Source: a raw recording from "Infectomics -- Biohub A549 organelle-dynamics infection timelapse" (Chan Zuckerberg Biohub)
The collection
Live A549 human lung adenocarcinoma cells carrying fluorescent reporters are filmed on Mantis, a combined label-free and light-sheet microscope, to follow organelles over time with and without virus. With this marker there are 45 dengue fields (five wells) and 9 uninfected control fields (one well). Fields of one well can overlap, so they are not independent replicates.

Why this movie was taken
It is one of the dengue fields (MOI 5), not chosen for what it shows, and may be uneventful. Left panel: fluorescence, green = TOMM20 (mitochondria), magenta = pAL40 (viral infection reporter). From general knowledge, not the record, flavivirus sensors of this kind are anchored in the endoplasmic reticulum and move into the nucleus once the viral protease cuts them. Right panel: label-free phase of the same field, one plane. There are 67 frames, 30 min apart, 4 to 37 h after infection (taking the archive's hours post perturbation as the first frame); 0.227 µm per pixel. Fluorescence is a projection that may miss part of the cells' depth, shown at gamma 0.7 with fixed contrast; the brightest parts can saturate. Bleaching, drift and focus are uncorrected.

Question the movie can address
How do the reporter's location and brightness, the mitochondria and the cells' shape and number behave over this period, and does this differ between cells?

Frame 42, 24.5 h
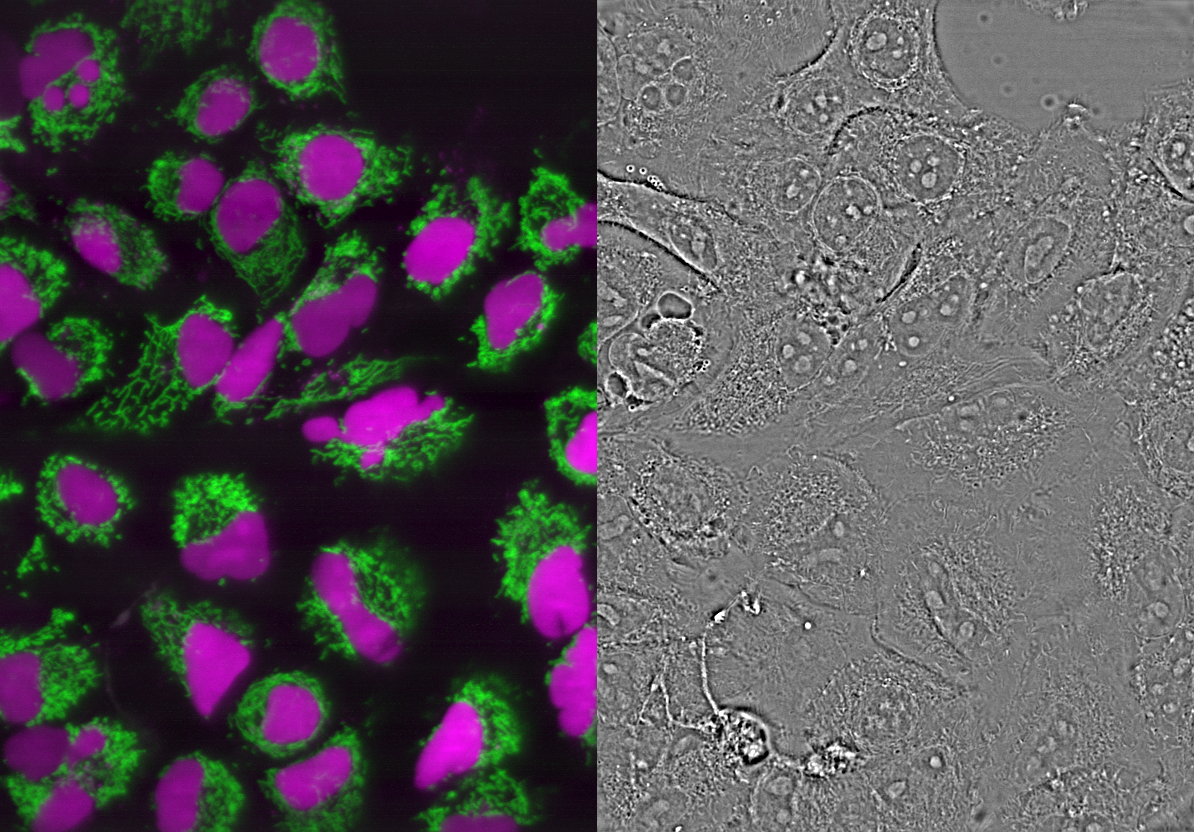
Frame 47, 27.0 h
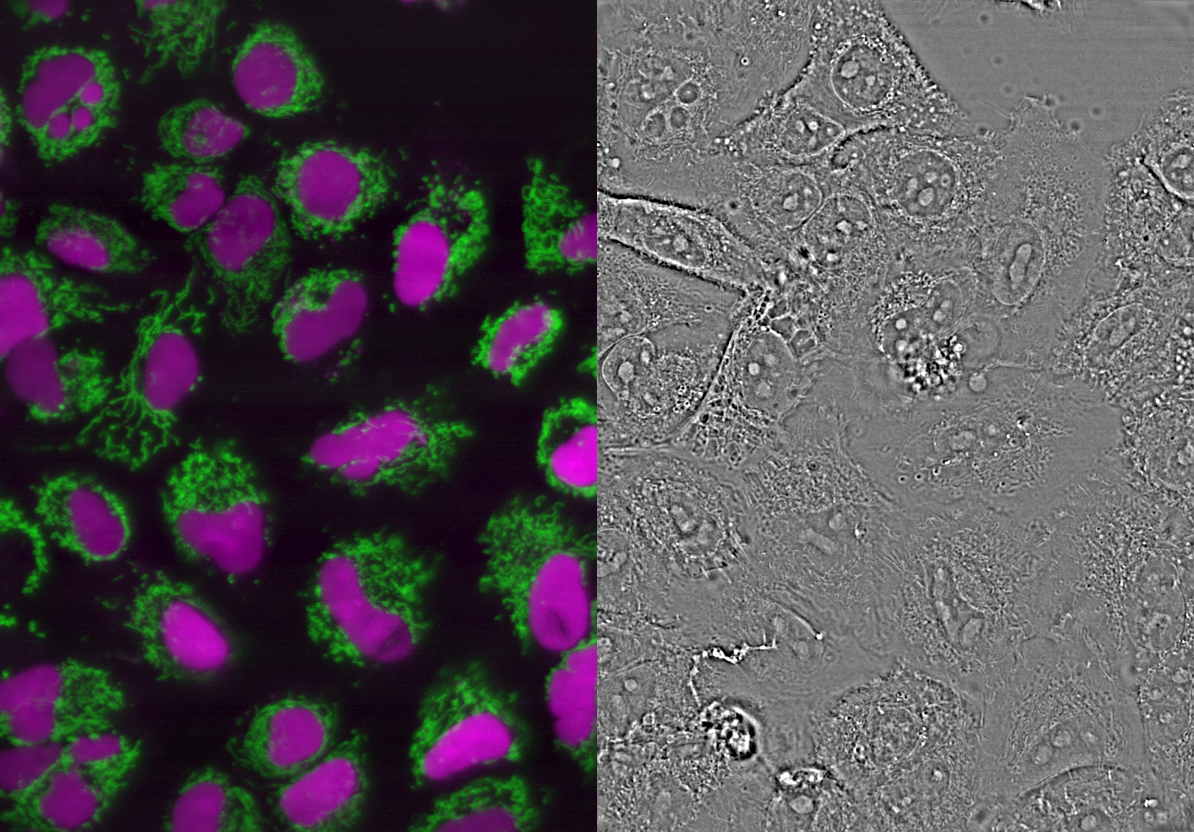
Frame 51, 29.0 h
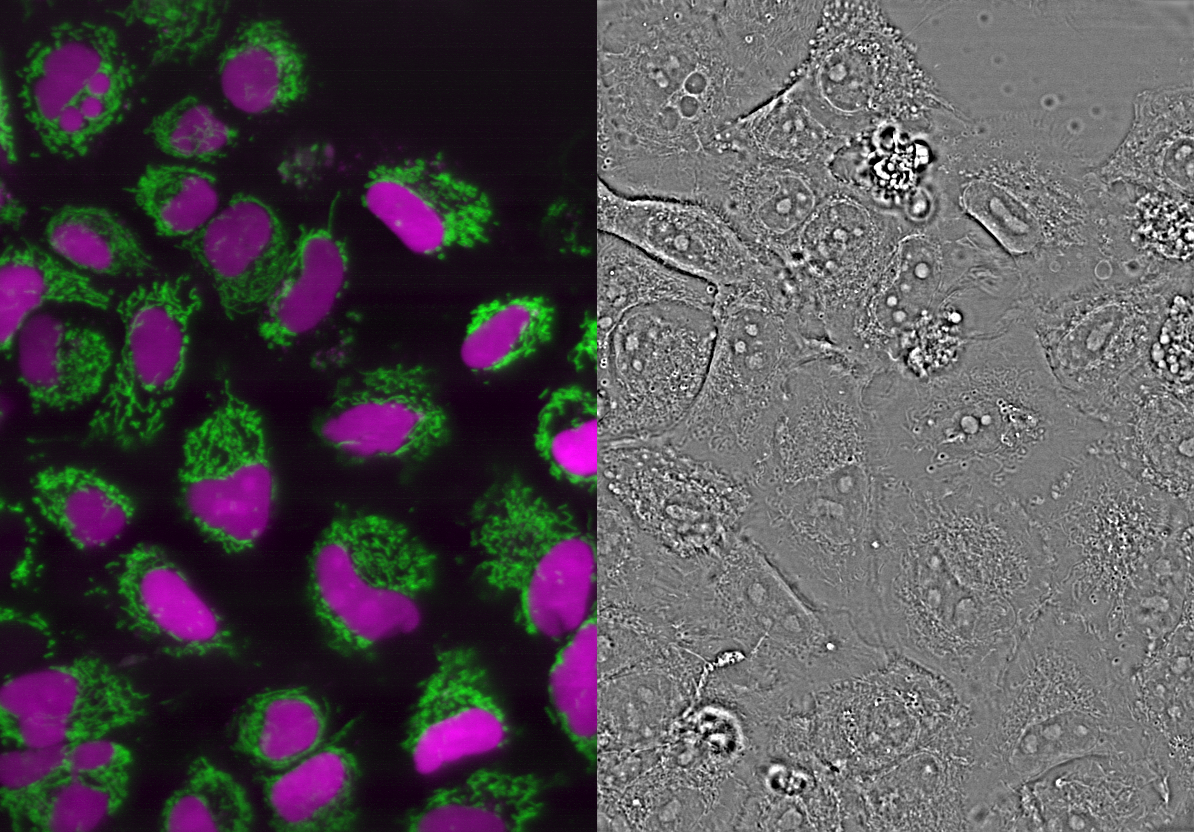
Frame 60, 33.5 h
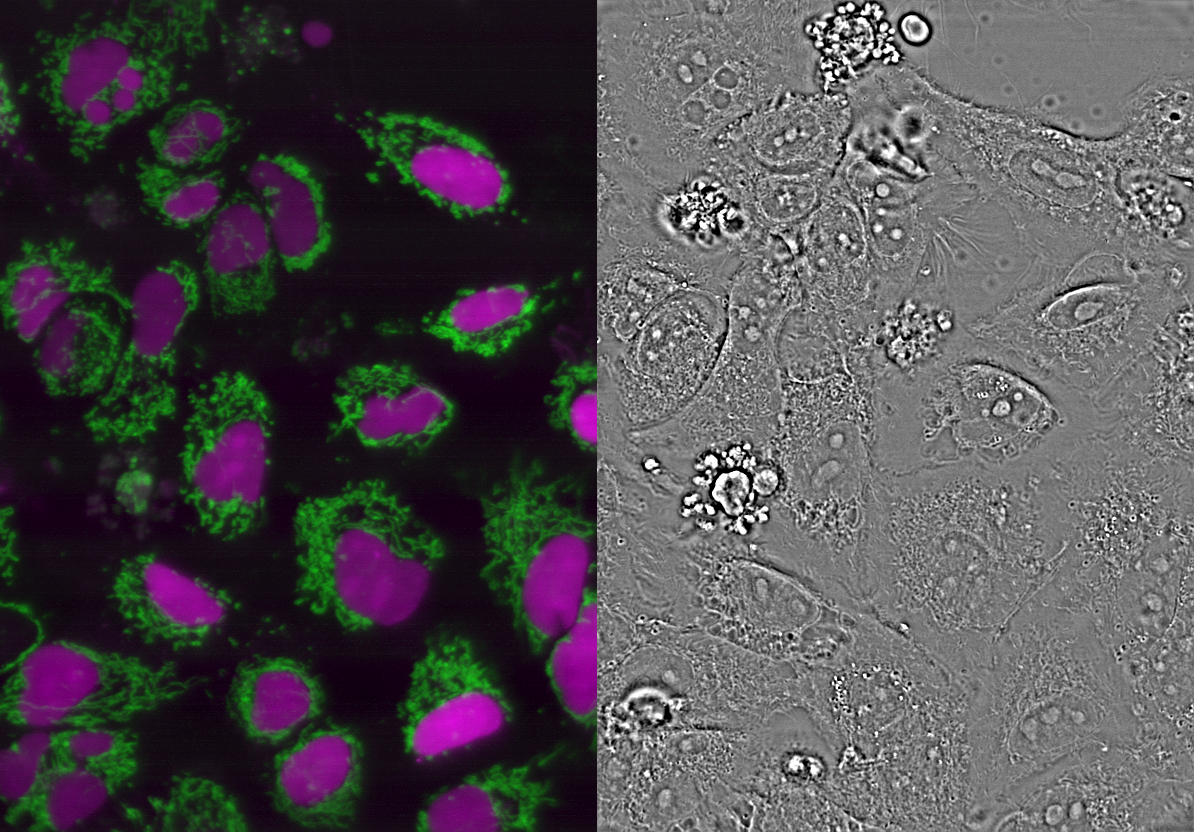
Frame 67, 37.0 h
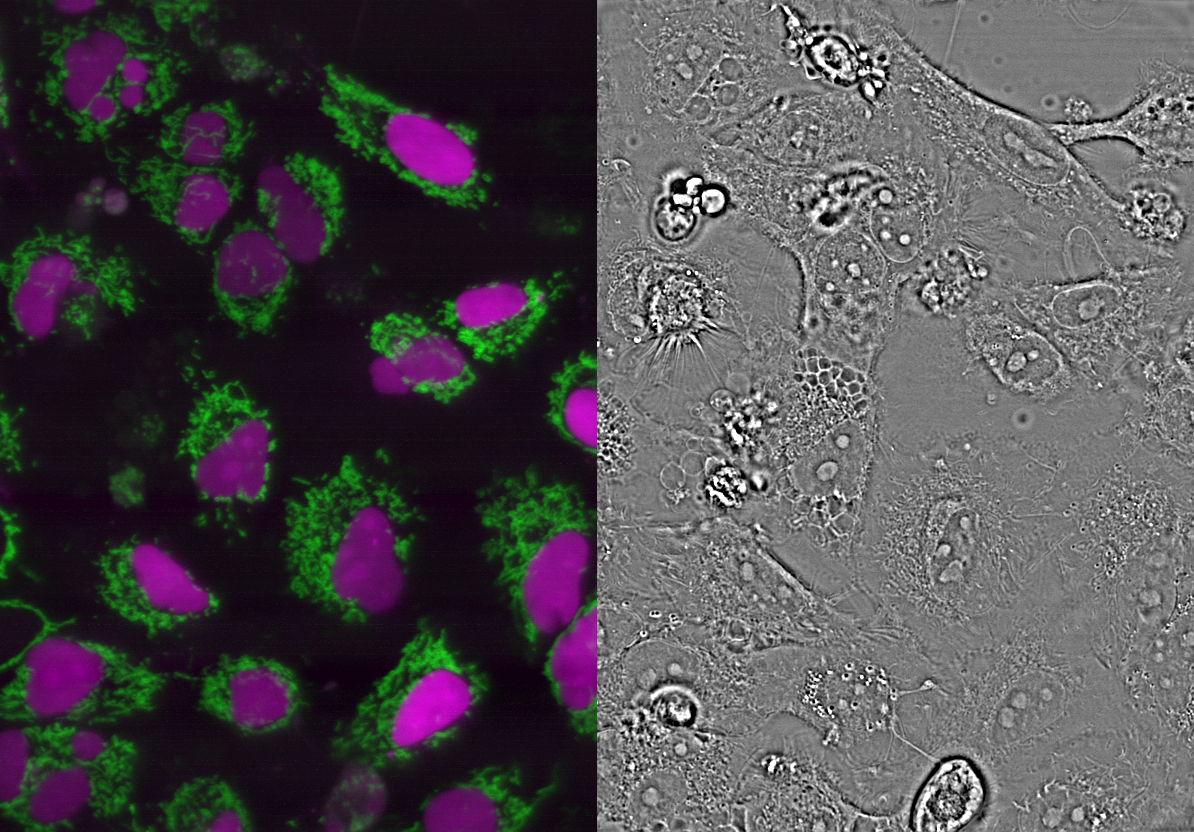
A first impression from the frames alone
Reversible vacuolation tends to appear in cells touching dying cells. Seen: most strong vacuolation episodes occur next to a death. The left-edge cell vacuolates soon after the 21 to 22 h death nearby. The foamy cell adjoins that debris and the cell that dies at 26 h. The upper cell is ringed by vacuoles when its neighbour blebs at 30 to 30.5 h, and the honeycombed cell adjoins later left-hand corpses. Vacuoles clear within hours in the first three while TOMM20 threads and nuclei persist. Inference: survivors may be clearing corpses or taking up fluid in response to dying neighbours. This would make the foam a neighbour response rather than direct viral damage. Foam sometimes precedes the adjacent death, so local stress shared by both cells is a real alternative.

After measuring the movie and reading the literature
Dengue cells vacuolate, often reversibly, not nearer corpses
Late in dengue infection some lung cells fill with large clear bubbles, and 7 of 13 such cells that were measured lost them again within hours, but bubble-filled cells were no nearer to dead cells than other cells were.

The test the neighbour claim needs came out against it. Across four dengue fields I listed 36 vacuolation onsets and 38 death positions. Vacuolating cells lie a median 38.6 um from the nearest earlier corpse; random nuclei in the same frames lie 36 um away (p=0.64). Only 8 of 36 lie within 25 um, fewer than the third expected by chance. Recent deaths, interior cells and the main movie alone lean slightly nearer (p=0.24, 0.25, 0.36); none is significant. New deaths fall within 35 um in the 6 h before onset for 12 cells and in the 6 h after for 10. The test had 92% power if 40% of onsets fell among the four nearest nuclei, 64% at 25%. A minority effect, or one from off-field deaths, remains possible.

The vacuolation itself is real. Late in infection single cells fill with phase-dark, rounded compartments, around the nucleus or as foam. Three of the first reader's four cells clear within hours; the honeycomb cell does not before the film ends. Among 13 vacuolating cells measured in four fields, 7 clear, 5 do not or only partly, and one probably dies later (a check with the images). A B4 cell gives a clean cycle, foaming at frames 53-57 and smooth by 58. Nuclei and mitochondrial threads persist in the four cells zoomed. Recovery may not last: a rounded cell sits at the left-edge cell's position at 37 h, and one B2 cell foams and is dead within two frames.

Large vacuoles appear in 4 of 4 dengue fields, with onsets at 23-35 h, and in neither of two controls, viewed hourly from frame 30 to 64. The controls share one well, so a well effect is not excluded.

Could processing produce this? The vacuoles are seen in the single-plane phase image, not the projection, so projection and averaging cannot create them. Vacuoles leaving that plane could mimic or exaggerate clearing, but neighbours and the cell's own nucleus stay in focus. The fluorescence projection cannot show whether vacuoles exclude the reporter. Thirty-minute frames limit timing.

The first reader's impression fits crowding: once corpses are common, most cells sit near one. That vacuolation is cell-intrinsic is inferred; cause, organelle and contents are untested. Reporter brightness does not predict it, and clustering is only suggestive (p=0.11).

The nearest paper opened reports transient vacuolation beside lysed cells with BK polyomavirus. Zika vacuoles leading to paraptosis-like death are also known. What is left as new is time-lapse reversal in some dengue-exposed A549 cells.

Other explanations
1. Neighbour response (corpse clearance, fluid uptake, released virus). For: individual cells beside corpses (main foamy cell; A4 at f43; B2 top cell at f46), and BK polyomavirus does this. Against: no excess proximity in 36 onsets, with power 0.92 for a 40% effect. About 15% as main cause; a minority cannot be excluded.
2. Shared local stress, vacuolating cells clustering: 31 um to the nearest other vacuolating cell within 4 h, 37 um by chance, p=0.11, and the null dropped nuclei within 9 um. Not shown. About 15%.
3. Reporter level picks the cells: mean rank 0.49 among nuclei, no evidence; some edge cells were matched to the wrong nucleus (up to 109 px).
4. Focus, phototoxicity or culture ageing: single cells change while neighbours in the same plane do not; not seen in controls. All controls are one well, so a well effect is not excluded. About 5%.
5. First step of dying: one B2 cell foams at f42 and is a corpse by f44, and the main lower-left cell probably dies later. True for some; delayed death of cleared cells after 37 h cannot be tested.

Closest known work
Nearest opened: PMC11581322 (passages read). BK polyomavirus causes transient endo-/lysosomal vacuolation in renal cells; late vacuolation mainly affects cells directly neighbouring lysed cells. Same: transient vacuoles in time-lapse, neighbour idea. Differs: virus and cell; the neighbour effect is present there and not detected here.
PMC6971992 (passages read): review; Zika ER-derived vacuolation ending in paraptosis-like death.
PMC9555206 (passages read): Zika vacuoles in neural progenitors, reduced by heparin.
PMC7508361 (passages read): Zika vacuolation in myoblasts.
Monel 2017, PMC5470047: tried, not in the open collection, known only through citing papers; whether it tested dengue or reversal is unknown to me.
PMC8121593 (abstract only): dengue exposure vacuolates monocytes through TNF-alpha.
PMC10803372 (abstract only): rapid reversible vacuolation through PIKfyve inhibition.
Left as new: time-lapse reversal in some dengue-exposed A549 cells.

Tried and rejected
Automated dark-blob counts rise in dengue and stay roughly level in controls, but corpses and granules drive them too, so they are not a vacuole score. An automated corpse mask also outlined vacuolated cells, so a manual catalogue replaced it. Fixed-ROI dark fraction is noisy when cells move. Reporter rank: no difference. Clustering: p=0.11. The last A4 zoom returned no picture; that cell's clearing rests on a check and its trace (18% to 6%). 
Not run: blinded scoring, cell-contact scoring, tracer or lysosome/ER markers (not in the data), the fifth dengue well, the other two control fields. Frames before 30 were only sampled in main, B4, A4 and controls, and not viewed in B2.

